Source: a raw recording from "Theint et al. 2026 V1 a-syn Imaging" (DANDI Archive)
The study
Thy1-jRGECO1a mice were injected in primary visual cortex (V1) with alpha-synuclein pre-formed fibrils, which seed aggregates, or a control solution, and imaged awake through a cranial window over the following months. The authors ask how cortical alpha-synuclein pathology affects spontaneous and visually evoked activity.

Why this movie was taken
It is one of many recordings, not chosen for its content. Mouse 123 is head-fixed, 8 months after injection; fibril or control is not stated. The plane is in upper-layer V1, 200 µm deep. jRGECO1a, a red calcium indicator, brightens when neurons and their processes fire; aggregates are not reported. Left: fluorescence, fixed contrast. Right: the same field as dF/F against each pixel's 30th percentile in this clip, black 0% to white +60%, smoothed, dim pixels damped; its faint flickering grain is photon noise. By protocol, gratings in one of 8 directions appear for 1 s with 3 s of gray between; onsets and directions are not recorded. The clip is 150 frames, 0 to 59.6 s, cut from a longer recording; each frame averages 4 raw frames (10 Hz, so 0.4 s), hiding faster changes. Frames are rigidly aligned; motion in depth remains. Pixels are 1.1 µm; orientation may be rotated or mirrored.

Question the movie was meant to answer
Which cells or processes, if any, change in fluorescence during grating presentation, when, and where?

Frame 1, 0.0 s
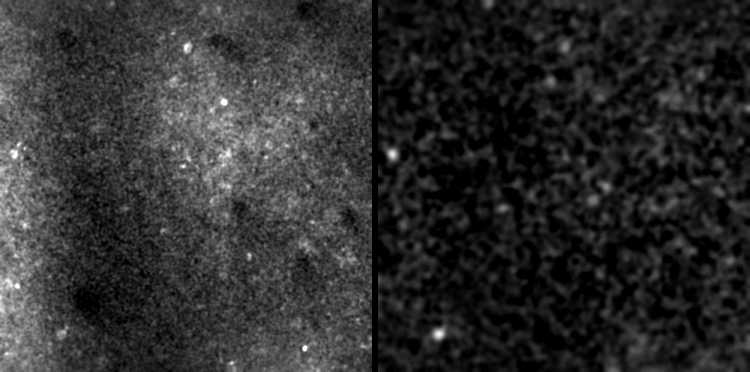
Upper-layer V1 is fairly quiet as the clip opens, with only a weak diffuse signal and a few small, isolated structures clearly raised. This layer holds excitatory neurons whose bodies sit in a mesh of dendrites and axons, the neuropil, crossed by vessels. In Thy1 lines the indicator is mainly in pyramidal cells. Spikes open voltage-gated calcium channels, and calcium binding brightens jRGECO1a until pumps and exchangers clear the ion; in four Thy1-jRGECO1a lines V1 cells lost half their signal within 110 to 180 ms [PMC6181368]. In healthy mouse V1, a grating drives scattered cells tuned to its direction, while running and arousal can raise activity more widely. The study asks whether seeded alpha-synuclein alters this; this mouse's treatment is unknown.

Here diffuse neuropil provides most of the resting fluorescence, and few cell bodies stand out. The broad dark band is probably the shadow of an overlying vessel, and the smaller dark patches may be vessels or unlabelled somata. Two compact sites are clearly above baseline, one at the field's edge beyond the band and one lower down, beside a round dark patch within it. They could be small somata or dendrites cut in cross-section. Many other bright puncta show no rise, so resting brightness alone does not indicate firing. The close-up region shows only weak spots near the noise, and one frame cannot link any signal to a grating.

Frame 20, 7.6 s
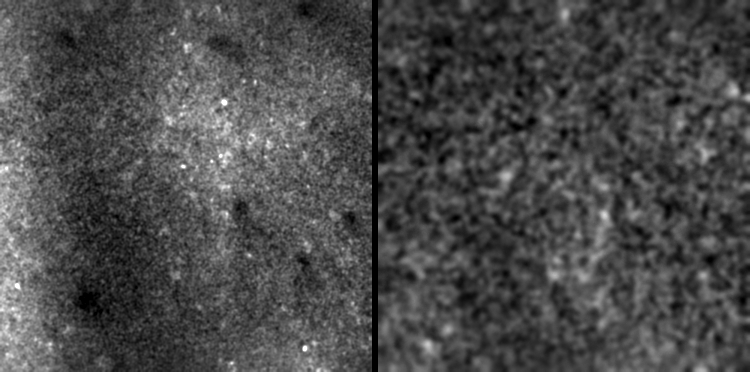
The neuropil now rises and falls together across most of the field, while individual structures fire only briefly. The two sites active at the start fell to baseline within 1.2 s, as expected for short calcium transients, and the one at the field's edge flared again at 4.8 s, so it probably fired twice. A different compact structure at the edge, beyond the dark band, lit up at 2.0 to 2.4 s and had weakened by 2.8 s. The strongest event comes at 7.2 s, when a small structure below the central puncta rises about 80% above its surroundings; less than half of that remains at 7.6 s, a course that suits one brief burst.

The diffuse signal is at its floor at 1.2 to 2.0 s, about 7% above baseline at 2.4 s, 12% at 4.4 s, at its floor again at 6.0 s, and 16% at 7.6 s. Shared synaptic input to many dendrites and axons could do this, driven by gratings or arousal; in mouse V1, neuropil responds to gratings more reliably than neighbouring cells do [PMC5519560]. The spacing is only roughly compatible with the 4 s stimulus cycle, and a few rises without known onsets cannot establish that. Movement in depth could add to the swings, but steady puncta neither brighten nor fade with them, which argues against a large shift. In the close-up, a faint elongated patch at 7.6 s may be a dendrite, but it barely exceeds the surrounding rise.

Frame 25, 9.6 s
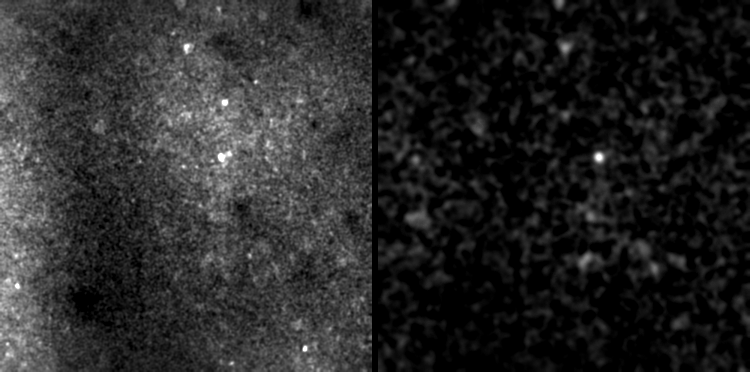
Several structures become active at the height of a field-wide neuropil rise, and the shared signal then ends within 0.4 s. At 8.0 s two compact sites exceed the raised neuropil. The lower one, beside a dark patch, weakens at 8.4 s and is gone by 8.8 s, which fits a short calcium transient. The central one vanishes at 8.4 s, returns at 8.8 s and stays bright through 9.6 s, suggesting repeated firing or a small structure moving through focus.

By 9.2 s many scattered sites are bright at once, as common visual or arousal input could produce. The neuropil then falls from about 17% above baseline to 2% by 9.6 s. That is fast, but with half-decay times of 110 to 180 ms in Thy1-jRGECO1a cells [PMC6181368], clearance could remove most of the signal this quickly if the shared input stopped abruptly. The mosaic of dark patches and steady puncta survives the fall almost unchanged, so a large shift in depth is not needed to explain it. A small one may still help to reveal the puncta that appear together at 9.2 s. No response can be assigned to a single grating.

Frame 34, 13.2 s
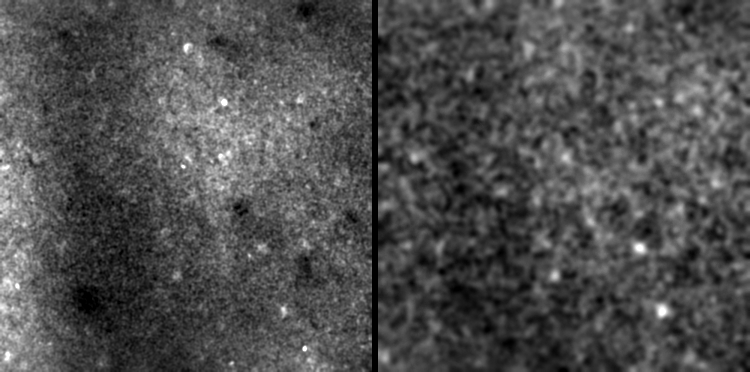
The cortex passes through a quiet trough and then brightens widely again, and a few compact structures rise well above their surroundings. The central site is gone by 10.4 s, so it either stopped firing or left focus. The neuropil stays near its floor through 10.8 s, climbs gradually, and is broadly raised by 12.8 to 13.2 s, least within the vessel shadow. A rise spread over about 2 s is slower than a 1 s grating response would usually be, so slow arousal-related input may contribute. Drift in depth is a weaker explanation for the broad rise, because the larger dark patches and steady puncta persist through it.

The local events are better candidates for firing. A site left of the former central one brightens from 12.0 to 12.8 s, then fades. Another, lower in the field and already bright once at 9.2 s, appears again at 12.8 s and stays bright at 13.2 s, when a third beyond it first lights up. Their staggered onsets suggest separate bursts in small somata or dendrites, although structures entering focus could look similar. None can be tied to a grating.

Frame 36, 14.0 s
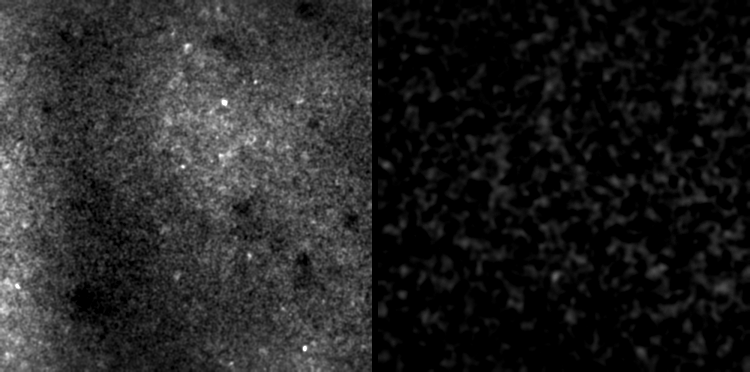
The raised calcium signal collapses across the whole layer, taking the local sites with it. The neuropil drops from about 18% above baseline to 7% by 13.6 s and is near its floor at 14.0 s. The two strongest sites, lower in the field, weaken at 13.6 s and are gone at 14.0 s, while a weaker neighbour persists at 13.6 s and leaves only a faint trace. Another compact structure, beyond the vessel shadow, lights up at 13.6 s and vanishes one frame later, as a very brief burst or a passage through focus would.

The end of shared input, followed by calcium extrusion, can account for this pace, since Thy1-jRGECO1a signals in V1 halve within 110 to 180 ms [PMC6181368]. The two strong sites disappear from the raw image as well, but an active structure that falls silent would do the same, so that does not point to a depth shift. A small one remains possible where fine puncta change. The fall comes 4 s after the last abrupt one, which is one stimulus cycle, but two falls cannot establish a response to gratings.

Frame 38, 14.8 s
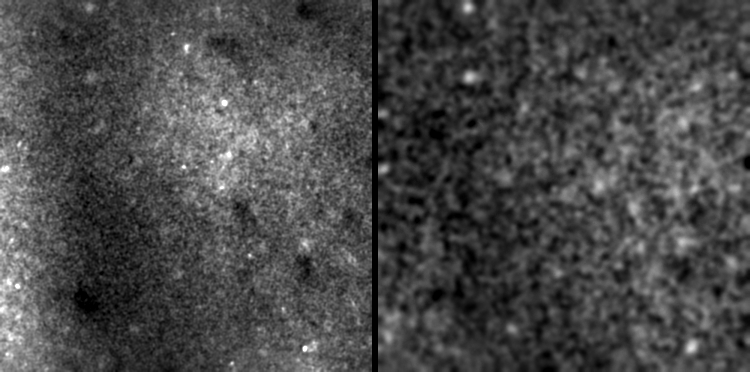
The neuropil brightens again within 0.8 s of its floor, probably through shared input to many processes at once. The rise is faint at 14.4 s, clearest on the side away from the vessel shadow, and covers nearly the whole field by 14.8 s. That is faster than the previous climb and reaches a similar height only about 1.6 s after the last peak. Both rises therefore cannot be onset responses to gratings 4 s apart, so any stimulus-linked component must be mixed with fluctuations that follow no stimulus, such as arousal.

Several compact sites exceed the neuropil only at 14.8 s: two soft, rounded patches near the upper vessel shadow, possibly somata, one at the field's edge beyond it, and one low in the field beside a persistently bright punctum. Their shared onset could reflect common visual or arousal drive. Structures entering focus could look the same, since fine puncta also change, although the larger dark patches keep their places and contrast. No cell can be called grating-responsive.

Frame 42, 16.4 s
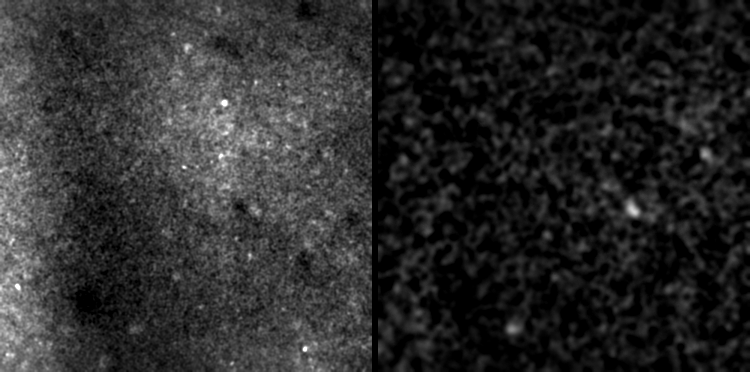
Three compact structures keep a raised calcium signal while the neuropil around them returns to baseline, making them the better candidates for local firing here. One low in the field appears at 15.2 s, and one beside a dark patch and another toward the field's edge appear at 15.6 s. The one beside the dark patch, which also fired at 8.0 s, peaks at 16.0 s at about 90% above its surroundings, and all three remain, weaker, at 16.4 s. Their fixed positions and decline fit calcium transients in small somata or dendrites, whereas the site at the far edge beyond the vessel shadow and the upper-central site flare only at 15.2 s.

The neuropil is highest at 15.2 s, about 21% above baseline, stays raised through 16.0 s, then falls to about 4% within 0.4 s. Clearance is fast enough for that if shared input ends abruptly, and the three sites outlasting the fall show that not everything left focus together. A small depth shift may still shape individual puncta. Staggered onsets do not identify a grating response.

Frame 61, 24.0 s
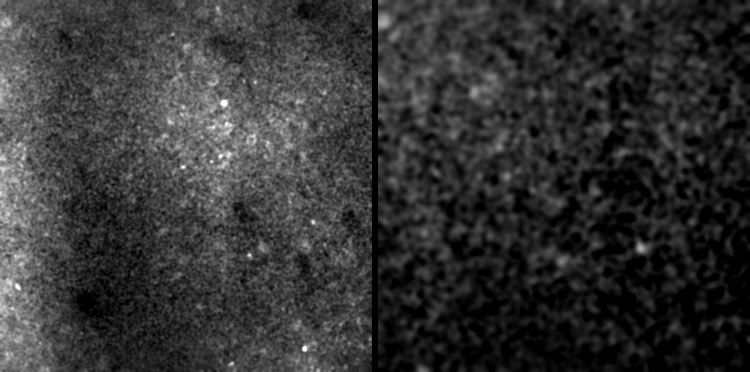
Individual structures brighten briefly at different times, against neuropil that keeps swinging on its own. The three sites left at 16.4 s are back to baseline by 17.6 s, consistent with calcium clearance. By then a spot among the central puncta has brightened while the neuropil is low, and it is faintly raised again at 21.6 s, suggesting repeated firing or a return to focus. The strongest event is a small, round structure low in the field that rises about 75% above its surroundings at 20.4 s and fades over the next 0.8 s, as a burst followed by calcium clearance would.

At 18.8 s a small ring near the central puncta is well above baseline, along with a structure at the far edge beyond the vessel shadow. Both signals are gone at 20.0 s, but the ring's outline remains, dimmer, so it probably did not simply leave focus. It may be a small soma with an indicator-poor nucleus, a good firing candidate.

The neuropil falls abruptly at 21.6 s, reaches its floor at 22.0 s and is broadly raised at 22.8 s. By 24.0 s it stays raised mainly around the upper vessel shadow, while a soft, round patch lights up lower down. This uneven shift could reflect local input or tissue tilting in depth; nothing ties it to a grating.

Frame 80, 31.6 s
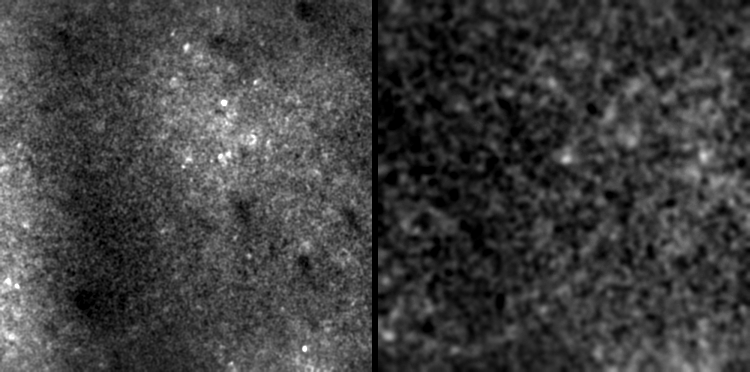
The neuropil keeps swinging between broad elevation and near-baseline, and its sharp falls now recur at about the spacing of the stimulus cycle. It peaks across nearly the whole field at 25.2 s, drops by 26.0 s, rises again at 28.0 to 29.2 s with a peak near 28.4 s, and falls by 29.6 s. With the fall at 21.6 s, these drops are roughly 4 s apart, as trial-linked input would produce, although the rises between them vary and no onset is recorded.

A few structures follow their own course. The soft, round structure that lit up at 24.0 s is raised again at 25.2, 28.0 and 29.2 s, so it may be a small soma or process firing repeatedly. The small structure below the central puncta that flared at 7.2 s brightens again at 25.6 s. At 31.6 s the soft structure is absent while the neuropil is raised, chiefly away from the vessel shadow, and two other compact sites and a central ring brighten. The ring is probably the one active at 18.8 s. It was indistinct at 28.0 to 30.4 s, which could mean low calcium or a small change of focus.

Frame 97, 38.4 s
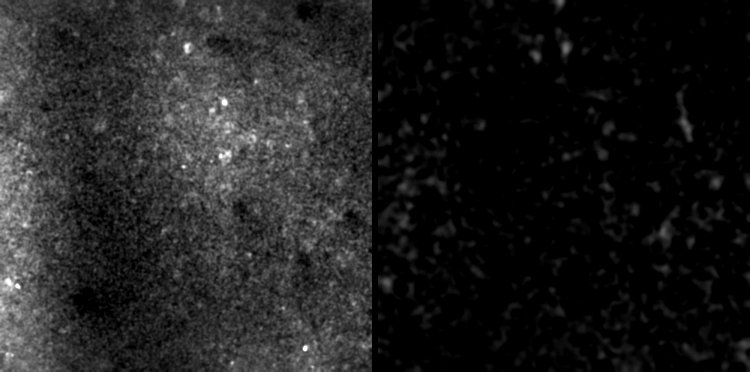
Thin, dendrite-like processes now stand out from the neuropil, and two structures beyond the vessel shadow fire strongly while the layer is mostly dim. At 34.0 s, fine lines and several compact sites light up while the neuropil is raised mainly away from the vessel shadow. At 34.4 s a site near the field's edge, the one active at 0.0 and 4.8 s, flares; it peaks about 70% above its surroundings at 34.8 s and is gone by 35.6 s. A neighbour below it follows nearly the same course. Repeated firing of small somata or dendrites fits this best.

The fine lines are gone by 35.2 s. At 38.4 s a different thin process, about 50 µm long, is faintly raised for one frame while the neuropil is at its floor, so shared neuropil fluctuation alone cannot explain it, though a branch crossing focus could look similar.

Among the central puncta, one site flares at 34.0 s and a neighbour about 10 µm away at 37.2 s, so nearby structures do not simply rise together. One punctum near the top dark patch stays bright from 34.0 to 37.6 s, then weakens; repeated firing or a small, lasting depth shift could sustain it. The neuropil swings are weak and irregular here, so the 4 s spacing is hard to follow.

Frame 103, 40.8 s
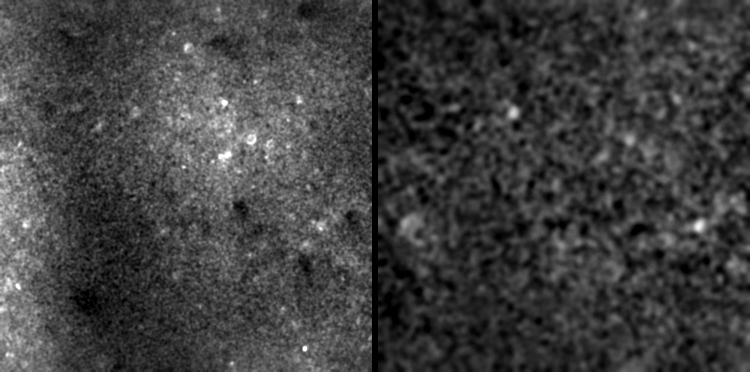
The neuropil brightens across nearly the whole field after a quiet spell, probably through shared synaptic drive to many processes. Its signal stays near the floor apart from a weak, patchy rise at 39.2 s. It then climbs at 40.4 s and by 40.8 s reaches about 12% above baseline, this time even within the vessel shadow. Visual or arousal input could act this fast. The timing matches the 4 s spacing of most earlier broad rises, but nothing shows when a grating began.

The small central ring exceeds its surroundings at 40.4 s, before the main rise, so it may be a soma that fired early. Its raw outline also becomes sharper, so it could have moved into focus. At 40.8 s two compact sites, near the vessel shadow and beside the far dark patch, and a soft, round patch beyond the shadow stand out. Nearby puncta merge and separate again over the interval, which allows for some depth movement on a small scale. The thin process raised at 38.4 s is gone by 38.8 s, so a single-frame branch signal remains unconfirmed.

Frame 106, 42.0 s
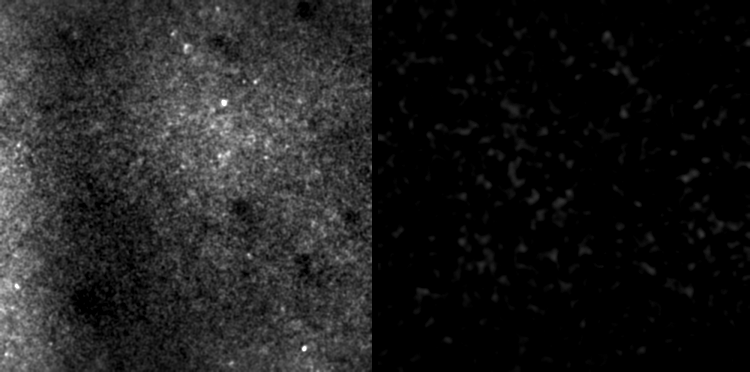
The raised signal collapses across the whole layer, at a pace that calcium clearance after shared input ends can explain. The neuropil is slightly lower at 41.2 s, about 8% above baseline, drops to about the baseline by 41.6 s and is at its floor by 42.0 s. Thy1-jRGECO1a signals in V1 halve within 110 to 180 ms [PMC6181368], so a two-step fall like this does not require tissue to leave the focal plane. This elevation of about 1 s could suit a brief grating response, but no onset confirms one.

The compact sites change partners before the collapse. At 41.2 s the site near the vessel shadow persists, while the one beside the far dark patch and the soft, round patch fade. A central punctum and a site near the lower dark patch flare, with a faint elongated process below. Only traces of the punctum and process remain at 41.6 s, as brief bursts would leave.

The central ring's outline is almost lost by 42.0 s and the merged punctum separates into small spots, while other bright puncta and the dark patches hold steady. Falling calcium in those structures could do this, as could a small local shift in focus, so the ring's early rise remains a tentative case of firing.

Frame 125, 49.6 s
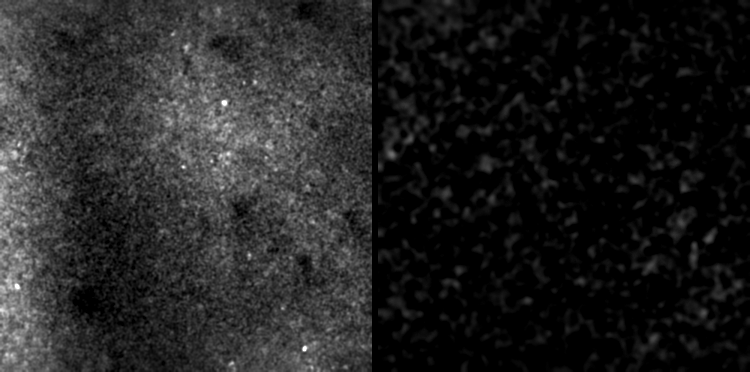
The neuropil swings through three more rises and falls, and a few small structures fire on their own schedule. The layer is broadly raised at 42.8 to 43.2 s, more weakly at 45.2 to 45.6 s and again at 48.0 to 48.4 s, and reaches its lowest signal so far at 46.4 to 47.2 s. Peaks at 40.8 and 43.2 s are too close for successive grating onsets, so fluctuating arousal or other untimed input must add to any visual drive.

The site beside the dark patch within the vessel shadow, active at 0.0 s, flickers weakly at 43.2 s, dips, and returns at 44.4 s, so it probably fired twice instead of holding its signal. At 45.6 s a structure at the field's edge flares, is stronger at 46.0 s and is gone by 46.4 s; it also flared at 9.2 and 11.6 s, but its border position makes entry into the field an alternative. The site beside the central dark patch, active at 8.0 and 16.0 s, brightens once more at 46.0 s. Several sites away from the shadow brighten at 48.4 s and are lost by 49.6 s.

By then the upper punctum has dimmed and a dark streak has appeared beside it, which a small depth shift could cause. No response can be assigned to a single grating.

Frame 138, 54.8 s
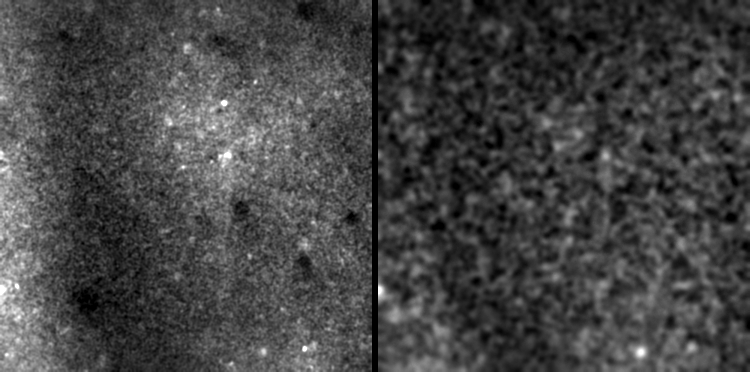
Two small structures low in the field give the clearest local calcium signals of this interval, because each brightens where the neuropil around it is still low. One, beside a persistently bright punctum, flares at 50.4 s. The other, rounder and stronger at about 78% above its surroundings, lights up at 51.2 s, weakens at 51.6 s and is gone by 52.0 s. This rounder one sits exactly where a similar flare faded over 0.8 s from 20.4 s, so it is probably the same small soma or process firing again.

The neuropil peaks briefly at 50.0 s, dips, rises broadly from 51.6 to 53.2 s, falls to its floor by 53.6 s and rebounds across the layer by 54.8 s. As it rebounds, the first structure brightens again at the same place, 4.4 s after its earlier flare. That suggests repeated firing and roughly suits the grating cycle, but one repeat without known onsets cannot show a visual response. A structure at the edge beyond the vessel shadow also flares, and a faint line below the central puncta may be a dendrite. The round vessel-like patch stands out more at 54.8 s, as expected when labelled tissue around an unlabelled vessel brightens; a small change of focus could add to this.

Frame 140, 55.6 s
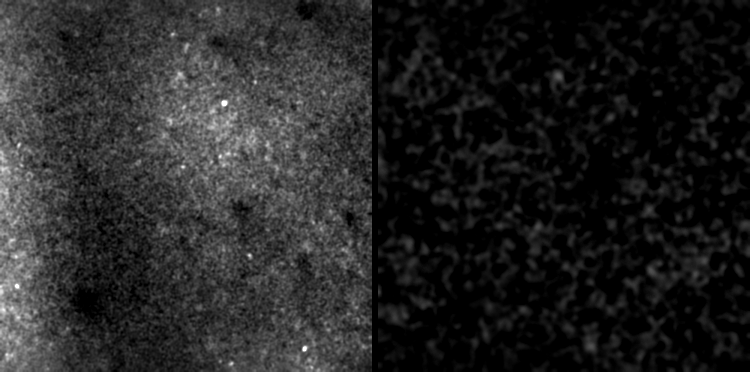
The layer loses its raised signal within 0.4 s, as an abrupt end to shared input followed by calcium clearance would produce. The neuropil is about 14% above baseline at 54.8 s, near its floor by 55.2 s and still low at 55.6 s. Thy1-jRGECO1a signals in V1 halve within 110 to 180 ms [PMC6181368], so a fall of this size in 0.4 s is fast but within reach of clearance. The round vessel-like patch loses contrast because the labelled tissue around it dims far more than it does, so this is not good evidence for tissue leaving the focal plane. The central merged punctum separates into small spots, which a small focus change could also cause.

The low structure that had brightened again and the edge structure beyond the vessel shadow both lose their signal by 55.2 s, as brief bursts would. The faint line below the central puncta is also lost, so a dendrite remains unconfirmed.

One small, elongated site beside the far dark patch stands out at 55.2 s, against the falling neuropil, and is gone at 55.6 s. A brief local calcium burst is possible, but so is passage through focus, and no grating can be linked to it.

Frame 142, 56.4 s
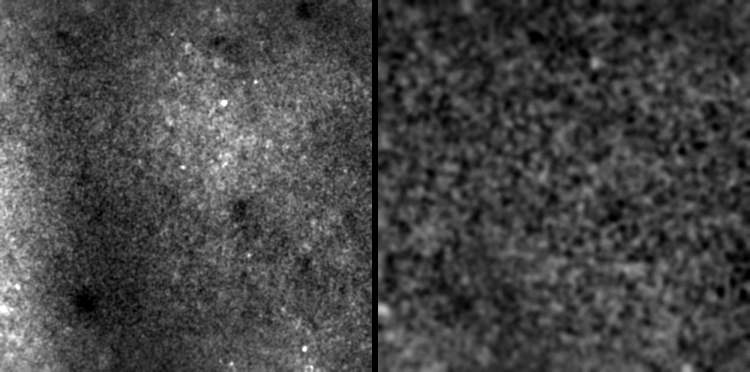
The neuropil brightens across the whole layer within 0.4 s, probably because many dendrites and axons receive shared synaptic drive. Its signal sinks slightly further at 56.0 s, then rises everywhere to about 14% above baseline by 56.4 s, somewhat more in the lower part of the field and least in the upper part. Common visual or arousal input could act this quickly. However, this rise comes only 1.6 s after the layer was last raised, at 54.8 s, so both cannot be onset responses to successive gratings.

Few individual structures rise above the neuropil: a tiny site near the upper dark patch and one at the field's edge beyond the vessel shadow, both first clear at 56.4 s. Either could be a brief local burst. The round dark patch within the shadow stands out more, as an unlabelled vessel would when the tissue around it brightens, while several steady puncta look fainter against the raised background. Neither change requires a depth shift. No soma or dendrite shows a convincing response.

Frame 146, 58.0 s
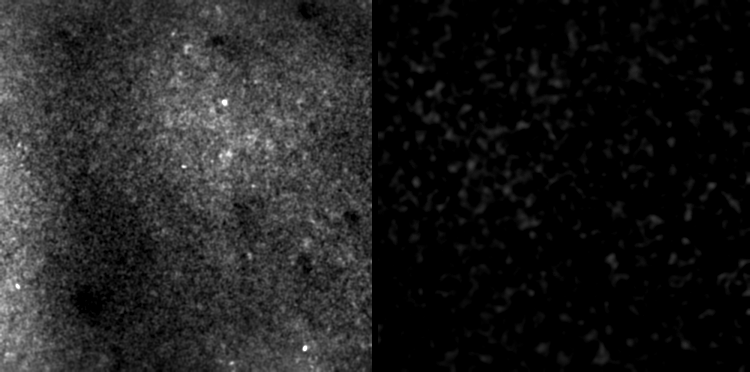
The neuropil reaches its peak and then loses its raised signal in stages, a course that fits calcium clearance as input ends earlier on one side of the field. The signal is strongest across the layer at 56.8 s, about 18% above baseline and 2.0 s after the raised frame at 54.8 s, which is still too soon for the next grating. By 57.2 s it holds mainly around the upper vessel shadow, near 20%, while the opposite corner has dropped to about 8%, and it falls steeply at 57.6 s to the floor at 58.0 s. Regionally different input could cause this uneven loss, as could tissue tilting through focus.

A compact site beside the lower dark patch flares only at 56.8 s, while a soft patch near the upper shadow lasts through 57.2 s. A short, elongated process appears faintly nearby at 57.6 s, too briefly to confirm a dendrite. By 58.0 s the patch within the shadow has lost contrast, as expected when the tissue around an unlabelled vessel dims, while changes in the central puncta leave room for a small depth movement.

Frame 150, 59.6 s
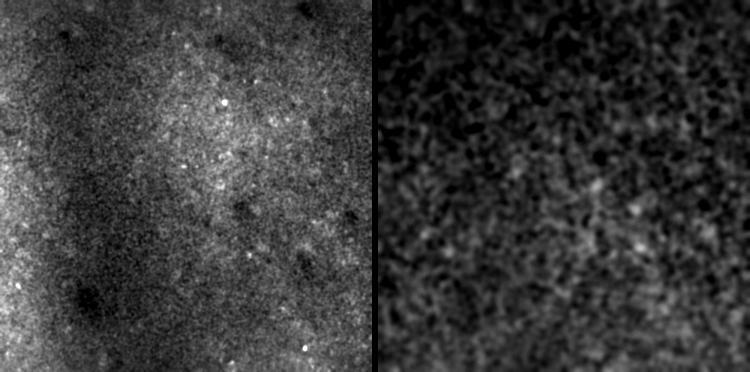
One small structure low in the field raises its calcium before the surrounding network does, making it the best candidate for repeated local firing. It flares at 58.8 s while the neuropil is still at its floor, weakens at 59.2 s as the neuropil rises, and no longer stands out at 59.6 s. It lies exactly where flares occurred at 50.4 and 54.8 s, so three bursts have now come 4.0 to 4.4 s apart, close to the grating cycle. That makes it a possible visually driven soma or process, but three events without recorded onsets do not prove it, and repeated passage through focus remains possible.

The neuropil brightens by 59.2 s mainly away from the vessel shadow, then by 59.6 s more widely and most in the lower half, where several compact sites emerge near the central dark patch. Shared visual or arousal drive could spread this way, with small depth movement perhaps shaping individual puncta. The clip ends mid-rise, leaving candidate bursts but no cell or process whose response to a grating is confirmed.

